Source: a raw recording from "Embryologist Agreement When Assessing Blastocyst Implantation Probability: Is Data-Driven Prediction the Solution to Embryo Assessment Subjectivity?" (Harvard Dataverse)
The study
The deposit holds 143 time-lapse recordings, each of one human IVF embryo. Its spreadsheets show that embryologists and a model graded the videos for implantation probability, and that three embryologists also gave morphology scores. There are no treatment or control groups.

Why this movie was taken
It is one recording of the collection, not chosen for any event. One living embryo sits in a round microwell of a time-lapse incubator (EmbryoScope-type, inferred). Grey is label-free transmitted light at one focal plane, with no fluorescent marker; the large ring is the well wall. 460 frames, about 15 min apart, run from 0.8 to 115.6 h on the instrument's clock (zero not stated; inferred insemination): frame 100 = 25.6 h, 200 = 50.6 h, 300 = 75.6 h, 400 = 100.6 h. No stimulus or treatment is recorded; insemination method, culture conditions and pixel size are unknown. Made from a compressed MP4, shrunk from 500 to 360 px, corner labels blanked, one fixed contrast, no registration. Out-of-focus parts are hard to see; abrupt whole-field shifts are probably instrument or dish handling.

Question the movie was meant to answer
How does this embryo's appearance change over the recording, and when, as a basis for grading its implantation probability?

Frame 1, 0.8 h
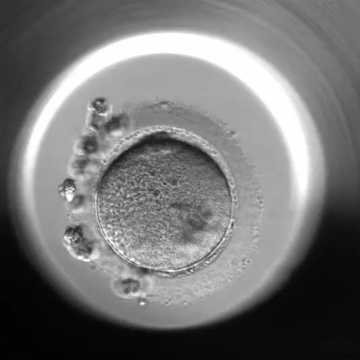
This is a human egg at the very start of IVF culture, a single large cell that must run its first days mostly on maternal stores. Its granular ooplasm holds the mitochondria, RNAs and proteins it will use. The zona pellucida, the glycoprotein shell that mediates sperm binding, is probably the broad pale coat. Clumps of corona/cumulus cells, left over from the follicle, cling to its outer edge on one side. Between zona and egg lies a narrow rim with granular texture, probably the perivitelline space.

Normally, sperm entry triggers calcium oscillations, cortical granule release and completion of meiosis II, with a second polar body extruded within a few hours. Pronuclei form and fade before cleavage at about a day. Major embryonic genome activation comes around the 4–8-cell stage, then compaction and a blastocyst by about day five. The recording follows which of these steps this embryo achieves, and when, as a basis for grading implantation probability.

At 0.8 h the egg is one undivided cell, with no pronuclei visible and no polar body I can identify confidently. If the clock starts at insemination, that is expected, but fertilization is not yet demonstrated. Its nearly complete stripping of cumulus suggests ICSI, though this is a guess. The diffuse darker patch in the ooplasm is unresolved, perhaps clustered organelles or something out of focus.

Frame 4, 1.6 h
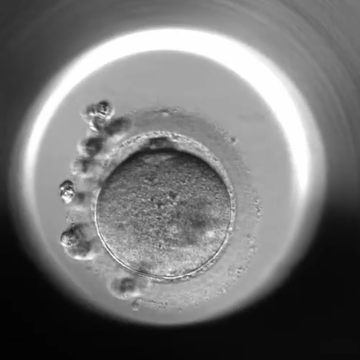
The egg is drawing its surface away from the zona at one pole. A thin, dark-filled crevice at 0.8 h widens steadily into a clear perivitelline space by 1.6 h, while the opposite side of the egg stays close to its coat. The granular rim stays with the zona as the egg retreats, so it is probably inner-zona or perivitelline material, not the whole perivitelline space as I suggested.

In the new gap sits a flattened dark body, already hinted at in the first frame, most likely the first polar body uncovered as the cortex pulls back. A second polar body just emerging is less likely so early, but not excluded. Such retraction could follow activation, when cortical granule release and cortical actomyosin remodelling enlarge this space, or recovery from handling or osmotic change. A pale lens beneath the nearby cortex might mark an organelle-poor spindle region, though this is a guess. No pronuclei are visible, so fertilization remains unproven.

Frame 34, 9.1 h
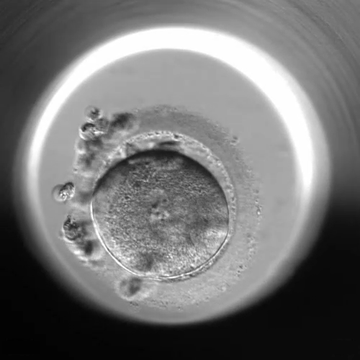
The egg now appears to be completing activation and assembling pronuclei, though no pair is clear yet. By about 2.6–3.1 h the space at the retracted pole holds at least two dark bodies, where one was obvious at 1.6 h. That fits extrusion of a second polar body beside the first, though a fragmenting or turning first polar body could look the same.

In the ooplasm, the dark central granules seen early on are still visible at 5.6 h and fade or leave focus by about 6.6 h. A paler patch then emerges at the centre and by 9.1 h is distinct, with small inclusions. It is probably a forming pronucleus, or two overlapping, excluding organelles and carrying nucleolar precursors; a vacuole or organelle cluster is possible. In other human zygotes, microtubules gather pronuclei centrally. Fertilization is now likelier but unproven.

The pale subcortical lens persists, weakening my meiotic-spindle guess. Attached cumulus cells shift and change shape slightly.

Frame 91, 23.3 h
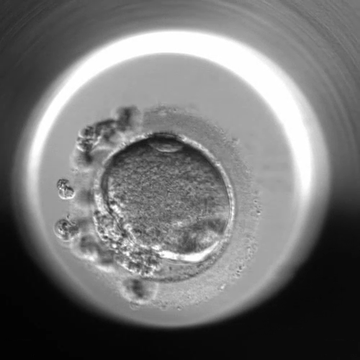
The zygote has completed its pronuclear stage and entered first mitosis. Two touching pronuclei become clear at the centre, which corrects my doubt at 9.1 h: this is a two-pronucleate zygote, good evidence of normal fertilization. Their nucleolar precursor bodies, scattered at 9.1–11.3 h, line up in two facing rows by 13.8 h. In other human zygotes this accompanies clustering of parental chromatin at the interface, helping both genomes join one spindle. The nucleolar bodies are still in place at 20.1 h and gone at 20.3 h, so envelope breakdown is abrupt, and the ooplasm then looks more uniform.

At 22.8 h, about 2.5 h later, the cell draws in from the zona around most of its edge, and by 23.1 h it has closed the gap at the polar-body pole. In other human zygotes first cleavage follows breakdown by about 2.6–3.1 h on average [PMC11989818]. A furrow cutting across the viewing axis, with daughters stacked, would shrink the outline this way, so cleavage may be under way; mitotic rounding is the alternative, and no furrow is seen side-on. From 23.1 h small fragments crowd the space opposite the polar bodies, probably cytoplasm shed by an overactive cortex during division. The persistent lens, now sharper, may be a vacuole or an overlying polar body.

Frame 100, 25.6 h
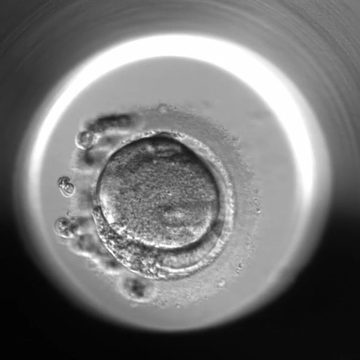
The embryo goes through a strong cortical deformation and then rounds up again, and it has probably already cleaved along the viewing axis. By 23.6 h the in-focus cell's side facing the fragments has flattened into an oblique wall, and the cell bulges alongside them. That face persists through 24.3 h, curves out by 24.8 h, and by 25.6 h the cell is nearly circular and smooth. The fragments remain outside it, spread along the zona. Uneven actomyosin tension during division, relaxing afterwards, would probably do this.

From 24.8 h a granular crescent with a smooth outer edge shows between the in-focus cell and the zona, beside the fragments. It looks like cytoplasm rather than empty perivitelline space, so it is probably the rim of a second blastomere lying mostly above or below focus. About 5.3 h have passed since pronuclear breakdown, later than cleavage usually takes, which favours a hidden division over a pending one; failed cytokinesis is not excluded. The in-focus profile is broad for one equal half, perhaps because the stacked cells are flattened or unequal. A pale oval deep in the ooplasm might be a re-forming nucleus or a vacuole. The lens loses its clean outline by 25.3 h, so it may be a reshaping vacuole or polar body.

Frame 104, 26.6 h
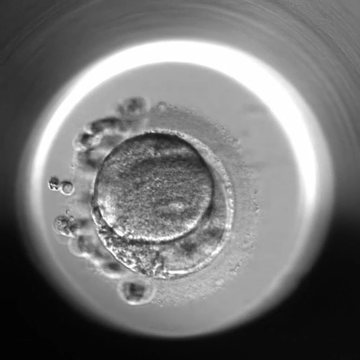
The embryo is probably two cells stacked along the viewing axis, about six hours after pronuclear breakdown, and both keep reorganising. The in-focus cell draws back a little further from the zona on the fragment side. The crescent beyond it widens, fills with granular cytoplasm behind a smooth outer edge and holds dark patches from 26.1 h. Organelle clusters in a second, out-of-focus blastomere would look like this; shed cytoplasm or polar body material is a weaker alternative, because the coarse fragments lie beside the crescent with a different texture.

Inside the main profile, the subcortical lens gives way by 26.3 h to a broad curved band crossing the cell near the polar-body end. This may be the edge of the blastomere overlapping above or below, or a membrane fold, which makes the lens less likely to be a simple vacuole. The deep pale oval persists, still ambiguous between nucleus and vacuole.

Outside the zona, one cumulus cluster resolves into a granular part and a smooth round part, and another rounded body emerges by 26.6 h. Cumulus cells are probably blebbing or moving, independently of cleavage.

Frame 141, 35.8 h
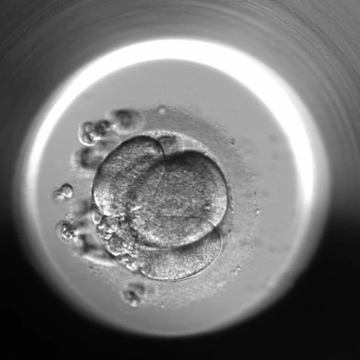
The embryo has gone through its second round of cleavage in one cell, and at least three blastomeres are now resolved. Between 28.1 and 33.1 h it was quiet, as in interphase, while the curved band inside the main profile sharpened into a cell-like edge and granular cytoplasm persisted in the crescent beyond it. Both support a two-cell embryo stacked along the viewing axis. Its true first division was probably around 22.8–23.6 h, when the cell drew in from the zona and fragments appeared.

The split is fast: there is no cleft at 33.1 h, a deep one at 33.3 h, and by 33.6 h a blastomere has spread to the opposite zona. By 35.8 h the cells have rounded and shifted, with faint edges crossing where they overlap. About ten hours between the presumed first and second divisions, and three cells at 33–34 h, are typical of other human embryos; a fourth cell could be hidden, and a direct one-to-three division is not fully excluded.

A small body in the cleft may be a polar body, perhaps the earlier dark patch. Fragments remain clustered, outside the large blastomeres.

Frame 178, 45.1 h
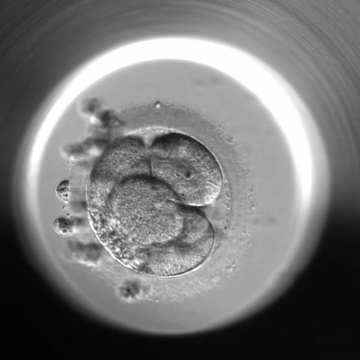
The embryo has most likely reached the four-cell stage, because its largest blastomere finally divided. From 35.8 to 44.6 h that cell stayed large and round while the two smaller ones barely changed, as expected if they are daughters of one first-cleavage cell and it is their undivided sister. It elongates at 44.8 h, and by 45.1 h it has been replaced by two smaller rounded cells, one against the zona and one overlapping its neighbours, separated by a deep cleft. A dark inclusion seen in the large cell from about 38 h now lies in the cell beside the zona, supporting this lineage.

The second divisions were therefore more than eleven hours apart (33.3 versus about 44.9 h); in other human embryos they usually fall within a few hours. A checkpoint delay, slow DNA replication or a spindle problem could explain this, and such asynchrony tends to lower implantation grading.

As the large cell slid under the small body in the cleft, a pale lens appeared there, so the earlier lens was probably an overlying polar body. The fragments look flatter, perhaps compressed or out of focus.

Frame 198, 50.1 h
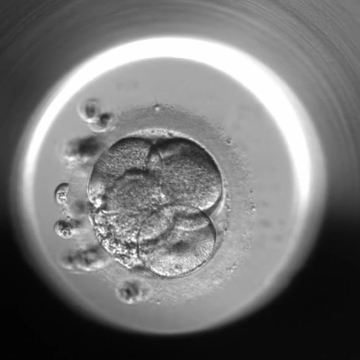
The embryo stays at about four cells and repacks them, with no new cleavage resolved. The fast phase falls between 45.8 and 46.8 h: the blastomere carrying the dark inclusion changes from an elongated wedge to a rounder cell, draws back from the zona, and temporarily loses a clear border with its overlapping presumed sister. By 47.6 h both are distinct again, and by 48.3 h the withdrawn cell presses against the zona once more. Cortical tension relaxing after the recent division, plus cells sliding to a closer fit, would probably do this. A further division along the viewing axis is not excluded, since the inclusion also leaves view.

From 48.3 h change is slow, as in interphase. The blastomere on the opposite side gains a nearly complete round outline crossing its neighbours, consistent with overlapping, uncompacted cells in a tetrahedral-like arrangement. Fragments look coarser and extend farther along the zona, so the flattening at 45.1 h was probably partly focus; fresh shedding is possible. No nuclei are clear enough to confirm four nucleated cells.

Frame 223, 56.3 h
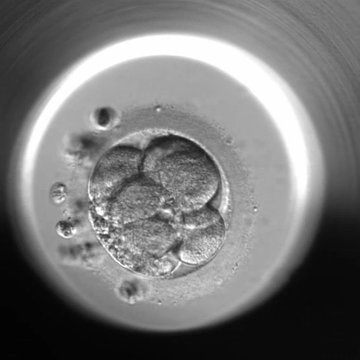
The embryo has begun its third round of cleavage, moving from four to at least five cells, probably six. The division is fast: between 50.1 and 50.6 h the blastomere with the complete round outline is replaced by a smaller, smooth, round cell against the zona, with a second cell profile beside the fragments. From 51.3 h a border also appears within the central blastomere. At first this could be a daughter overlapping its neighbour, but by about 56 h two closed outlines lie there, so the central cell has probably divided too; overlap prevents a sure count.

If the first cell to divide comes from the 33 h cleavage, its cycle lasted about 17 h, plausible for this stage, but its lineage is uncertain. The larger upper blastomeres persist, so the asynchrony continues.

After 52.1 h the cells mainly settle. The newly rounded cell broadens against its neighbours, probably as mitotic cortical tension relaxes and contacts spread. Clefts stay distinct, so compaction has not begun. Small bodies at the central junction are probably fragments trapped between cells.

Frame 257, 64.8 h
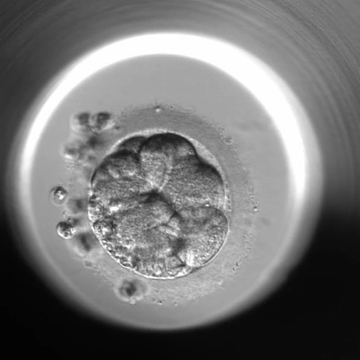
The embryo continues its asynchronous third cleavage round, reaching at least seven cells, perhaps eight or more with overlap. Between 56.3 and 59.1 h an extra cell emerges at the zona behind the cleft between the two upper blastomeres, as the doubled contour of the larger one disappears. It is probably a new daughter, although a hidden cell sliding into view would look similar.

After a slower phase of repacking, the large upper blastomere divides between 63.3 and 64.8 h. A notch opens in its outer surface, and a curved border runs inward to the embryo centre, separating a domed cell from its presumed sister. If this mother arose from the division near 44–45 h, its cycle lasted about 19–20 h, so the early delay is carried forward.

Some inner borders are hard to follow, but the outer clefts remain deep, which argues against established compaction. Fragments persist in their original sector, showing no clear sign of absorption.

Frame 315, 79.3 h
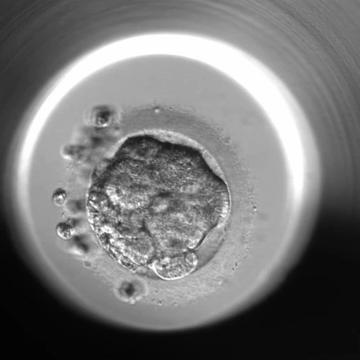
The embryo finishes another set of cleavages and then compacts. Through 74.6 h its blastomeres stay rounded and deeply cleft while they divide and repack, and an additional small cell profile appears beside the zona by 74.6 h. I count at least nine cells, with overlap hiding the true number.

Compaction starts by 76.8 h, when neighbours on the side away from the fragments flatten into a shared outer edge, and it is fastest between 76.8 and 79.3 h. By then most clefts and inner borders are lost, and the mass pulls off the zona in places with a taut, angular outline. In other human embryos, actomyosin contractility drives this, with E-cadherin holding contacts together. The timing is within the usual range despite the early asynchrony.

Compaction looks partial. A small granular cell or large fragment, rounded by 76.8 h, remains outside the mass, and the fragments still line their sector. Whether it was extruded or never joined is unclear; such exclusion can lower grading.

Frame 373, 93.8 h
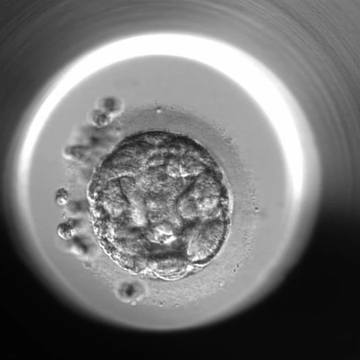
The embryo deepens compaction, briefly loosens it, recompacts, and then probably begins to cavitate. At 81.8 h most inner borders are gone, but by 84.1 h several rounded cells bulge out with deep clefts between them. By 86.6 h most have flattened back, leaving one protruding. Cells rounding for another, loosely synchronous division would explain this reversal, although simple loss of adhesion is possible.

The mass stays compact at 89.1 h. By 91.3 h curved borders and pale and dark gaps open inside it, and by 93.8 h the embryo nearly fills the zona. These gaps are probably small fluid pockets that will feed a blastocoel. In other mammalian embryos, outer cells seal with tight junctions and pump sodium inward, drawing water after it. Renewed decompaction is the main alternative, since no single cavity or inner cell mass is resolved.

The excluded small cell can no longer be followed reliably, so its permanent exclusion is less certain. Fragments persist along the zona.

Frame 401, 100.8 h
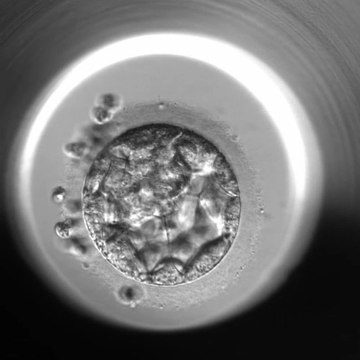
The embryo is now a blastocyst, with fluid held in one dominant cavity and the outer cells stretching around it. It gets there after a setback: the gaps seen at 93.8 h largely disappear by 95.1 h, and by 96.1 h rounded cells with deep clefts bulge out. My earlier pockets were therefore probably leaky or transient, or partly decompaction, perhaps because dividing cells disturbed the seal.

Lasting cavitation begins around 97.3–98.6 h as a cleft on the side away from the fragments, and is fastest from 98.6 to 100.8 h. The profile becomes smooth and round and widens by about a tenth, while the zona thins slightly, as expected if a sealed trophectoderm pumps in ions and water follows. Wedge-shaped cells lining the cavity are probably trophectoderm; fine lines across it may be their borders or cytoplasmic strands.

The inner cell mass probably lies in the denser group opposite, but is not yet distinct. Fragments look flattened against the zona.

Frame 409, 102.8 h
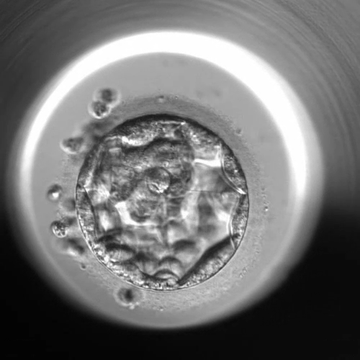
The blastocyst keeps expanding, and its fluid now separates an inner cell group from the outer wall. The profile widens steadily by about 8–9% in two hours, equal to roughly a quarter more volume if it is near-spherical, while the zona thins. The trophectoderm is therefore probably sealed well enough to hold fluid driven in by ion pumping. Its cells flatten unevenly: the dome opposite the dense group sinks and several side cells become thin, while others stay thick.

From 101.8 h a pale gap opens behind the dense group, and by 102.6 h that group is a lobed mass with clear edges. This is probably the inner cell mass, attached to the wall above or below focus, though trophectoderm seen face-on may contribute. Fine strands still cross the cavity, perhaps cell extensions or contacts being stretched.

A rounded body sharpens within the mass by 102.6–102.8 h. It could be a cell rounding for mitosis, a dying cell or a fragment; no chromosomes are visible to decide.

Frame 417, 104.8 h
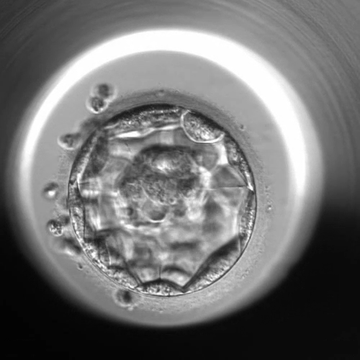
The blastocyst keeps expanding while its inner cells gather into a more compact mass. The profile widens by another 8–9% in two hours, and attached cumulus cells are carried outward with the stretching zona. Fluid is therefore still entering faster than it leaks, probably through continued ion pumping behind tight junctions.

Until 104.1 h the dense group stays lobed and bridged to nearby wall cells. By 104.6 h those bridges have parted and cavity surrounds a rounded mass, the probable inner cell mass. Cell adhesion and cortical tension may be rounding it up as the wall moves away. It probably remains attached above or below focus.

In the same half hour, a wall cell beside the lost bridge becomes a sharply outlined dome. This is probably trophectoderm rounding for mitosis, or recoiling as contacts break; no division is visible. Other wall cells stay flattened and angular, joined to fine strands. The rounded body within the mass is lost from view by 103.1 h, so its identity remains open.

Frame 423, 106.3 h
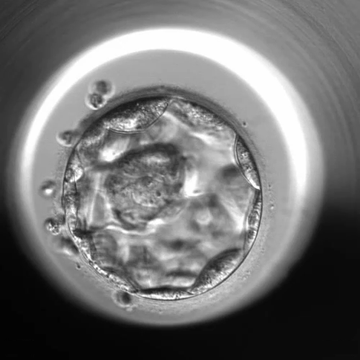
The blastocyst keeps expanding: its profile widens by another 6% or so in 1.5 h, roughly a fifth more volume if near-spherical. Its width grows at about the same absolute rate as in the previous two hours, so on a larger sphere the net fluid gain per hour is at least as great. Ion-driven water entry is therefore not yet limited by leakage or zona resistance, and the trophectoderm is probably still well sealed.

The domed wall cell flattens between 105.1 and 105.6 h with no two daughters in view. Meanwhile its neighbour thickens into a dome, and a cell farther round the wall rounds up from 105.8 h. Such turn-taking could be successive mitotic rounding, with division out of plane, or shifting cortical tension as the wall stretches; recoil from a single broken bridge no longer explains it all.

The probable inner cell mass loses its separate lobes by about 105.6 h, then shifts toward the cumulus-bearing side as cavity opens opposite. By 106.3 h a dark band links it to the nearby wall, perhaps a tether or overlying trophectoderm, which supports off-focus attachment. The fine strand on the opposite side is no longer distinct, probably broken, retracted or out of focus.

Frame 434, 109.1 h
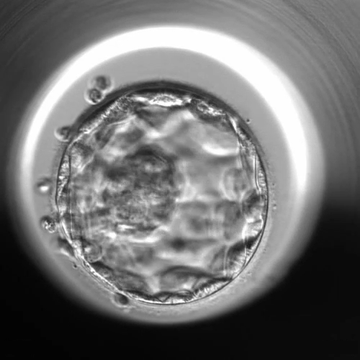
The blastocyst is probably adding trophectoderm cells while its expansion briefly stalls and then resumes. Its profile widens about 6% over 2.8 h, compared with a similar gain in the previous 1.5 h, but the slowing is not even: width barely changes between about 107.4 and 107.9 h, then grows again at close to its earlier rate. A steadily stiffening zona would not give this pattern. A short leak or weakened seal as wall cells remodel is more likely, though nothing here reports the junctions.

Just before the stall, between 106.8 and 107.3 h, the large domed wall cell gives way to a granular cell and a smaller dome with a cleft between them. This is the best candidate yet for trophectoderm division, supporting mitotic rounding, although a neighbour moving into focus could look similar. The small dome then flattens by 109.1 h, as expected if a daughter respreads under wall tension. Other short domes appear around the wall from 107.3 h, leaving it divided into more, smaller segments.

The probable inner cell mass smooths into a compact oval by 107.3 h and stays toward the cumulus-bearing side. By 109.1 h its edge there blurs into surrounding cells, probably through overlap or focus; real loosening is less certain. The zona remains unbreached.

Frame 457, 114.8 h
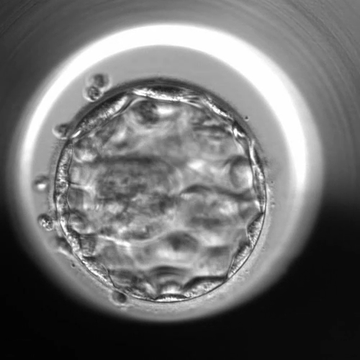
The blastocyst reaches its largest size and then gives a little back, in small sudden steps rather than by simply levelling off. It widens a further 2% to a peak at 109.9 h. Within one 15 min interval, by 110.1 h, the width then falls by about 2%, roughly 6–7% of the volume if near-spherical, and the outer surface of the zona comes in with it. A second drop of about 2% follows near 114.1 h after slight regrowth, leaving the width within about 2% of that at 109.1 h. Brief leaks, as pressure strains the seal or wall cells contract or divide, would probably do this, with pumping then holding the volume. These are far from collapse: the wall stays against the intact zona.

The probable inner cell mass is again a compact, clear-edged oval at 110.1 h, so the blurring at 109.1 h was not lasting loosening. A small protrusion on its cavity-facing edge at 111.1–111.8 h, probably a bleb or stretched contact, is gone by 112.8 h. The mass then gradually loses its outline and by 114.8 h looks broader and flatter. It may be spreading on the trophectoderm, or tilting or leaving focus behind overlying cells.

The trophectoderm keeps remodelling as many short, scalloped segments. A dark body rounds up just inside the wall from 111.8 h and persists, so cell death or a face-on cell now seems likelier than brief mitotic rounding.

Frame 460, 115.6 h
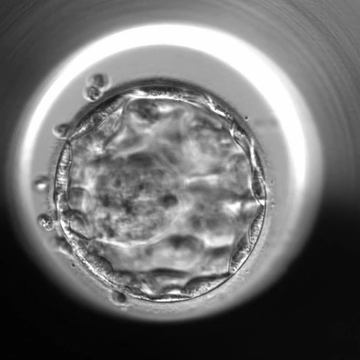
The blastocyst ends the recording holding its volume while its wall and inner cells keep remodelling. Its width is unchanged and the zona unbreached, so fluid entry still appears balanced by leakage and resistance, with no collapse or hatching.

A domed cell bulging into the cavity from the wall opposite the cumulus loses its sharp outline between 114.8 and 115.3 h, without two daughters in view. It probably relaxed or moved out of focus. Meanwhile a trophectoderm cell near the paired cumulus bodies develops a clearer, angular inner border, fitting continued tension shifts between neighbours.

The probable inner cell mass looks rounder and granular again, with a curved cavity-facing edge, so tilt or focus now explains its flattening at 114.8 h better than lasting spreading. A compact dark body sharpens at its margin by 115.3 h, perhaps a dying cell or a fragment, though a cell entering focus is possible. Full expansion favours grading; early asynchrony and fragmentation count against it, and implantation remains unknown.

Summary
A human zygote builds a blastocyst by dividing without growing, then sealing an epithelium that pumps fluid inward. Here two pronuclei were clear by 13.8 h and vanished between 20.1 and 20.3 h. First cleavage, hidden by overlap, probably fell around 22.8–23.6 h, as the cell drew in from the zona and fragments appeared. Further divisions were asynchronous: 33.3 h to three cells, 44.6–45.1 h to probably four, 50.1–50.6 h to at least five, and at least seven by 64.8 h. Compaction, which other embryos drive with actomyosin and E-cadherin, began near 77 h, loosened at 84.1 h and recovered by 86.6 h. Small gaps at 91–94 h did not last. Lasting cavitation began at 97.3–98.6 h, and one dominant cavity was present by 100.8 h. The probable trophectoderm then stretched, thinning the zona, while a probable inner cell mass gathered by about 105 h. Expansion was steady until about 107 h, paused near 107.5 h, resumed and peaked at 109.9 h. Two small sudden drops of about 2% in width followed, at 110.1 and about 114.1 h, without collapse or hatching.

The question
The movie answers this partly: the main changes and their timing are clear, but exact cell counts and implantation potential are not. The single undivided egg at 0.8 h reaches normal two-pronucleate fertilization (13.8 h), has fragments and a hidden cleavage outline at 26.6 h, and is a deeply cleft, multicellular embryo at 64.8 h. It compacts at 76.8–79.3 h, is a cavitated blastocyst at 100.8–102.8 h and is expanded within a thin, unbreached zona at 115.6 h. Blastocyst expansion favours a good grade; uneven cleavage timing and fragments count against it. Inner cell mass quality stays uncertain at one focal plane, and no outcome is shown.

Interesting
1. The two presumed first-cleavage sisters divided more than eleven hours apart (33.3 versus about 44.9 h). A checkpoint delay or chromosome error in one lineage could explain it. I am fairly sure of the delay, less of the lineage. Multi-plane imaging with labelled chromatin, then single-cell sequencing, would test it.

2. Compaction reversed twice, at 84.1 and 96.1 h, before stable cavitation. Dividing cells may have rounded and broken an immature seal. I am confident of the loosening, not its cause. Imaging chromatin, E-cadherin and ZO-1 together, with a fluid tracer, would separate division from junction failure.

3. The zona thinned greatly between 100.8 and 115.6 h, to about a third where a surface bead marks its outer face, while that face moved outward much less than the inner one. Zona thinning by about half is usual in other human blastocysts [PMC11595650]. By rough estimate, stretching at constant volume may not explain the change here; compression or protease digestion might contribute. Confidence is low, because the outer edge is blurred. Measuring zona volume in three dimensions, with and without protease inhibitors, would test it.

